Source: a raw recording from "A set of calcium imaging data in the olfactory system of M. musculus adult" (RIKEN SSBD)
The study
In vivo two-photon GCaMP imaging of the adult mouse olfactory system, from sensory neurons to mitral/tufted cells, comparing activity during different nasal airflows and odors at several dilutions.

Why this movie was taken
It is one of a series testing benzaldehyde and valeraldehyde under periodic or continuous airflow; at least one other recording has the same caption. Here, mitral/tufted cells (dendrites in glomeruli, inferred) are filmed with benzaldehyde 1:100 and periodic airflow, one artificial sniff per 0.6 s (conditions inferred from file labels, the sniff period also from the series' signals). GCaMP (variant not recorded) brightens when calcium rises. Both panels show the same 509 x 24 µm strip, 0.66 µm per pixel. Top: fluorescence, lightly smoothed. Bottom: dF/F against the mean of 47-52 s, 4 µm blur: black no change, red +30%, yellow +80%, white +150% or more, blue -25%, cyan -50%. 207 frames, 0.106 s apart, each the mean of 3 scans, cover 47.0-68.8 s of a 76 s recording. Odor times are not recorded; onset near 54 s is inferred from other trials. No motion or bleaching correction, so tissue movement or focus shifts can also change brightness. Nobody chose it for what it shows; it may be uneventful.

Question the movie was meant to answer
Does calcium in this strip change during benzaldehyde with pulsed airflow, and if so when, where and in which direction?

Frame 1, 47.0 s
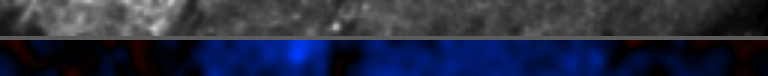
Mitral and tufted cells carry the olfactory bulb's output. Each principal apical dendrite typically branches into a tuft within one glomerulus, where sensory axons expressing the same odorant receptor release glutamate onto it. Periglomerular and short-axon cells inhibit these tufts and couple neighbouring glomeruli, so an odor can excite some and suppress others. Work elsewhere shows that many sensory neurons also respond to airflow pressure, so each artificial sniff may drive the tufts even without odor. The experiment asks how benzaldehyde, probably arriving near 54 s, changes calcium on top of that 0.6 s rhythm.

At this pre-odor moment, the finely textured neuropil looks like several dendritic territories, probably glomeruli, with darker gaps and a few small bright profiles between them. Two broad adjoining central territories sit modestly below their own 47-52 s mean, most strongly in a spot just beside the bright profiles that separate them, while the brightest territory near one end and the opposite end stay close to theirs. The central tufts are therefore probably in a calcium trough, perhaps between sniff-driven inputs, rather than being inhibited by odor. That the dip is regional argues against a uniform brightness change, but one frame cannot exclude local tissue movement or slow drift.

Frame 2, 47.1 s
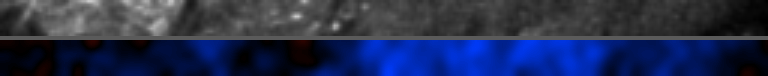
The two central territories part ways within about 0.1 s. The one nearer the brightest territory returns to within about 3% of its pre-odor mean, while its neighbour, beyond the bright profiles, falls further, to about 18% below its own. If this is calcium, the tufts of these probable glomeruli are at different phases of the sniff rhythm, one receiving input as the other's calcium is still being cleared.

The sharpest change sits in one compact profile inside the first territory, perhaps a cell body or thick dendrite, which was the deepest part of the dip and is now marginally above its mean. The tissue around it moves by no more than about 0.3 µm, so sideways displacement is a poor explanation; the profile has more likely begun to fill with calcium slightly ahead of the tufts. A small focus shift remains possible from two frames alone. A calcium origin would predict that both the flare and the neighbour's dip recur every 0.6 s.

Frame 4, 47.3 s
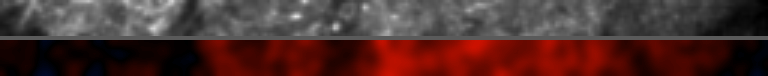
The tufts of the central glomeruli now fill with calcium in turn, probably as one artificial sniff drives glutamate release from their sensory axons. The territory nearer the brightest one leads, climbing within 0.1 s to about 12% above its mean, with its compact profile rising further, and then holding near that level. Its neighbour, about 18% below its mean at 47.1 s, first recovers to about 5% above and by 47.3 s is about 17% above. The dimmer territory beyond follows more weakly, to about 9%, while the brightest stays near its mean.

The small bright profiles and the ring-shaped cell body hold their places to within about 0.3 µm as the neuropil around them brightens up to sharp borders, so tissue movement explains this poorly. The neighbour's dip at 47.1 s was therefore probably a calcium trough. The lag fits work elsewhere showing that mitral/tufted responses to an inhalation vary widely in latency, more than sensory input alone explains (PMC6597857). This precedes the presumed odor; repetition near 47.8 s would support sniff drive.

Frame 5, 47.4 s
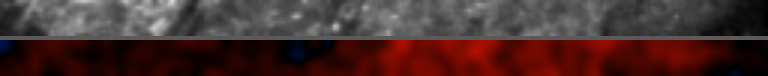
The leading central glomerulus, nearer the brightest one, is now clearing its calcium. Its tufts fall from about 11% above their mean to about 3%, while those of its neighbour beyond the bright profiles stay about 15% up and the dimmer territory past that brightens to about 11%. The first to rise is thus the first to fall, as expected if one sniff drives these glomeruli at different delays. Sensory input to the leader has probably ended, letting pumps and exchangers remove calcium, perhaps helped by local inhibition; the frames cannot separate these.

The leader's compact profile dims in place, which argues against sideways movement, though a focus shift remains possible. A small patch around it dips just below its mean, too slightly to count as inhibition. The brightest territory gains only about 4%, too little in one cycle to show whether its tufts follow the sniff.

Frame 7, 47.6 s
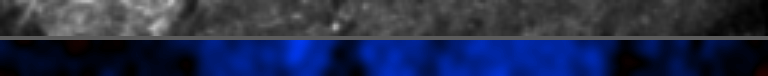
The central glomeruli complete their calcium cycle as their tufts empty in the order they filled. The leader falls about 7% below its mean by 47.5 s, when its neighbour beyond the bright profiles is only back near baseline. By 47.6 s both sit about 13-14% below, while the weaker territory past them lags and ends about 4% below its mean. Pumps and exchangers are probably clearing calcium between sniffs. Because the reference mean averages over whole sniff cycles, this trough need not mean inhibition.

The trough returns about 0.6 s after the one at 47.0 s and is again deepest at the leader's compact profile, beside the bright profiles that separate the two glomeruli. One repeat supports sniff drive. A focus shift locked to the airflow could also recur, but a single shift would not easily empty neighbouring glomeruli in sequence. The ring-shaped cell body and brightest profile hold position, and the brightest territory barely dips, making a uniform brightness loss unlikely.

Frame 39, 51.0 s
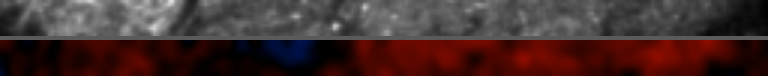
Sniff-driven calcium cycling continues in the central glomeruli with no clear buildup or fading, as expected if the airflow keeps pacing sensory input before the presumed odor. The leader's tufts swing about 12% either side of their mean, the neighbour's about 17% and the far territory's about 9%. Around 50.6 s the leader is again in its trough, six 0.6 s periods after 47.0 s. It then rises first, the neighbour beyond the bright profiles peaks about 0.1 s later, and the weaker territory peaks last, at 51.0 s, as the leader falls. Each tuft rises in about 0.2-0.3 s and declines more slowly, consistent with a burst of input followed by calcium clearance.

A compact profile in the leader flares and dims in place each cycle, slightly ahead of the neuropil around it, so it is probably a cell body or dendrite filling with calcium. The strip moves sideways by less than 0.1 µm in time with the sniff, and a single focus shift poorly explains the staggered order. The same strip under continuous airflow lacks this rhythm, so airflow pulses rather than heartbeat probably pace it. The brightest territory follows too, by about 4% and last of all.

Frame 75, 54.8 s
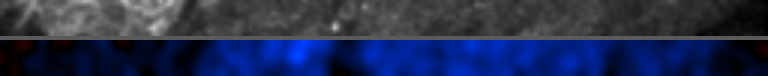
The sniff rhythm still governs the central glomeruli about 0.8 s after the presumed odor onset, with no sustained calcium rise yet. Benzaldehyde probably has not reached the sensory neurons. The leader peaks at 54.4 s and its neighbour beyond the bright profiles at 54.5 s, swinging between roughly 11-15% and 13-19% either side of their means, as before. The leader's trough at 54.8 s falls thirteen 0.6 s periods after 47.0 s, so its tufts remain locked to the airflow.

The weaker territory beyond reaches only about 4% above its mean at 54.6 s, against about 12% at 51.0 s. Its peaks had already slipped from about 10% at 52.8 s to 4-5% at 53.4 and 54.0 s, so this looks like cycle-to-cycle variation in a weakly driven glomerulus rather than odor-evoked inhibition.

The brightest territory dips about 6% around 54.3 s and recovers late, strengthening the suggestion that its tufts follow the sniff weakly.

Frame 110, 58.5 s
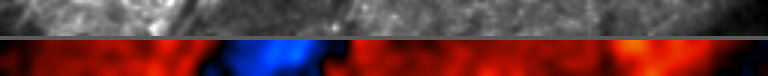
Benzaldehyde has now probably reached the sensory neurons: calcium breaks from the sniff pattern at about 54.9 s, as the next cycle begins. Within 0.2 s the neighbour's tufts leap from a trough to about 105% above their mean, and the brightest territory's to about 60%. The far territory follows 0.2 s later, also to about 105% at 55.3-55.4 s. Excitation then partly adapts: the neighbour's sniff-driven peaks settle near 75% by 56.8 s, with troughs close to baseline, while by 58 s the brightest holds about 20-45% and the far territory about 25-45%. The far territory now peaks around 58.3-58.4 s, as the neighbour bottoms out, so its input or its release from inhibition comes later in the cycle.

The leader goes the other way. Its core gains only about 6% at 55.0 s, then cycles about 10-20% below its mean with its ripple roughly halved and its compact profile no longer flaring. Glomerular inhibition could do this, but reduced glutamate input is at least as likely: in other work, suppressed mitral/tufted calcium nearly always accompanied suppressed glutamate (PMC8059884). The fibres along the glomerular borders brighten as the tissue shifts by well under a micrometre, so they probably fill with calcium too. Movement poorly explains opposite, sharply bounded changes.

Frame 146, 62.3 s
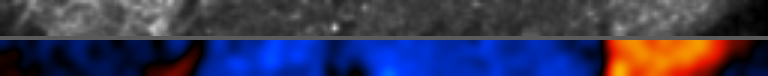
The glomeruli leave mixed odor excitation together, probably because benzaldehyde stops arriving between about 60.5 and 61.0 s, six seconds after the response began. The neighbour's tufts, still peaking about 75-80% up at 60.4 s, miss their next peak and sink to 25-30% below their mean by 61.4 s, beneath their pre-odor trough. The brightest territory falls from a last peak of about 42% at 60.65 s to slightly below baseline by 61.4 s, and the leader sinks to about 25% below. Both central glomeruli keep only a faint sniff ripple, so their input is probably weakened or its effect inhibited.

The far territory does the reverse: as the others collapse it bursts to almost 90% above its mean at 61.0-61.1 s, nearly twice its preceding peaks of 45-48%, then declines through peaks of about 64% at 61.8 s and 48% at 62.3 s, back near its pre-odor sniff timing. Release from inhibition or from over-strong sensory drive could cause such an off-burst; elsewhere some mitral/tufted cells respond to falling odor concentration (PMC6397952). Tissue shift is well under a micrometre and cannot explain opposite changes next door.

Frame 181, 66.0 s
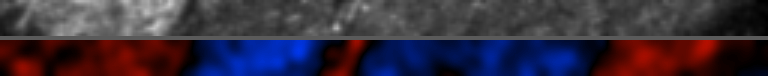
The glomeruli are recovering their sniff rhythm as the odor response fades, though calcium has not fully returned to its pre-odor state. The neighbour's peaks climb cycle by cycle, from about 18% below its mean at 62.3 s to about its mean at 65.9 s, nineteen periods after its 54.5 s peak, while its troughs stay near 25% below. The leader recovers more slowly, its peaks rising from about 18% to 3% below its mean, and its compact profile flares again at 65.7 s. The leader again peaks about 0.1 s ahead of its neighbour, so sniff-driven input is regaining control with the old order, but from a lowered floor.

The far territory has lost most of its excitation, its peaks falling steadily from about 48% to 17%, while the brightest moves from slightly below baseline to peaks of about 8% up. Odor clearance with lingering inhibition could explain this; adaptation remains possible, and slow drift of about half a micrometre could contribute to the offsets. An oblique fibre beside the bright profiles brightens by about 10% with the cycle, through calcium or airflow-locked focus change.

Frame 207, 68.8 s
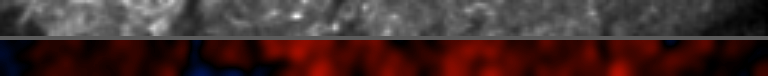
The glomeruli have largely regained their pre-odor sniff cycle, so the benzaldehyde response appears reversible. The leader refills first, its compact profile flaring at 68.7 s while the neighbour is still at its deepest, about 17% below its mean. By 68.8 s the neighbour is about 9% above and the leader about 7%. Their troughs, at 68.6 and 68.6-68.7 s, fall about thirty-six periods after those at 47.0 and 47.1 s, so the odor did not lastingly shift this timing. The leader's floor is still slightly low: it reaches about 17% below its mean between sniffs, against about 13% before the odor.

The far territory now empties almost to its mean between sniffs, and the brightest peaks late, about 12% up near 68.4 s, which supports weak sniff following. Odor clearance and fading inhibition probably explain the recovery, although adaptation remains possible. A brief jolt of the tissue, about 2-3 µm along the strip at 66.15-66.35 s and undone by 66.5 s, produces the patchy changes then and is not activity. The overall returns make bleaching or permanent drift unlikely causes of the earlier offsets.

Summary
Sensory axons excite mitral/tufted dendrites within glomeruli, where local inhibition shapes each tuft's output. Before odor (47.0-54.8 s), the tufts followed each 0.6 s artificial sniff, swinging about 12% (leader), 17% (neighbour), 9% (far) and 4% (brightest) either side of their means. The leader peaked first, its neighbour about 0.1 s later, then the far and brightest territories. The same strip under continuous airflow shows no such rhythm before odor, so the airflow pulses pace it.

Odor responses began near 54.9 s. The neighbour and far territory rose about 105% and the brightest about 60%, all within 0.5 s, while the leader rose only briefly and then fell below its mean. Excitation partly adapted but persisted to about 60.5 s. Near 61.0 s the neighbour and brightest collapsed together and the far territory burst to about 90%. Both central glomeruli then sat 20-30% below their means, and sniff cycling recovered gradually, nearly complete at 68.8 s.

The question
Yes: calcium changes during the presumed benzaldehyde period, from about 54.9 to 60.5-61.0 s, in both directions and differently by glomerulus. The brightest territory rises to 60% and declines to peaks near 45%; the neighbour peaks at 105%, then about 75% on every sniff; the far territory rises to 105%, then about 25-50%; the leader's core stays about 10-20% below its mean. After 61.0 s the neighbour joins the leader below its mean while the far territory decays from its burst. The answer is clear for when, where and direction, but partial for cause: odor times are unrecorded and there is no odorless control. A second trial of the same strip gives the same pattern, about 0.9 s later throughout, so it is reproducible. Sideways movement is well under a micrometre, except for a brief jolt near 66.3 s; focus shifts cannot be excluded but poorly explain opposite neighbouring changes.

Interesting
1. Suppression follows odor offset. The neighbour passes from 75% peaks to 25-30% below its mean between 60.4 and 61.4 s, just as the brightest collapses, and takes several seconds to recover. The second trial repeats this. Lingering inhibition or reduced sensory input could explain it; elsewhere, suppressed mitral/tufted calcium nearly always came with suppressed glutamate input (PMC8059884). Confidence is high for the reversal, low for cause. Test: record valve timing, vary odor duration and image sensory axons alongside.

2. The far territory bursts as its neighbours collapse, to almost 90% at 61.0-61.1 s, nearly twice its preceding peaks; the second trial repeats it, but two valeraldehyde trials do not. Falling odor concentration excites some mitral/tufted cells elsewhere (PMC6397952); release from inhibition is another possibility. Confidence is fairly high for the burst, low for cause. Test: compare axonal glutamate release with tuft calcium across dilutions.

3. Sniff order changes during odor and then returns. The leader's weak ripple peaks together with its neighbour, while the far territory's lag behind the neighbour grows from about 0.05 to 0.25 s; afterwards the leader leads again. This suggests airflow and odor drive combine differently in each glomerulus. Confidence is fairly high for the far territory's lag, moderate for the leader, whose signal may be contaminated by its bright neighbours. Test: vary flow and sniff period with a calcium-insensitive reference dye.

4. Pulsed airflow may sustain the neighbour's response. Under continuous airflow it rises about 80% once, then only 10-20% per cycle, against about 75% on every sniff here. One continuous trial makes confidence low. Test: repeat both flows in alternation.

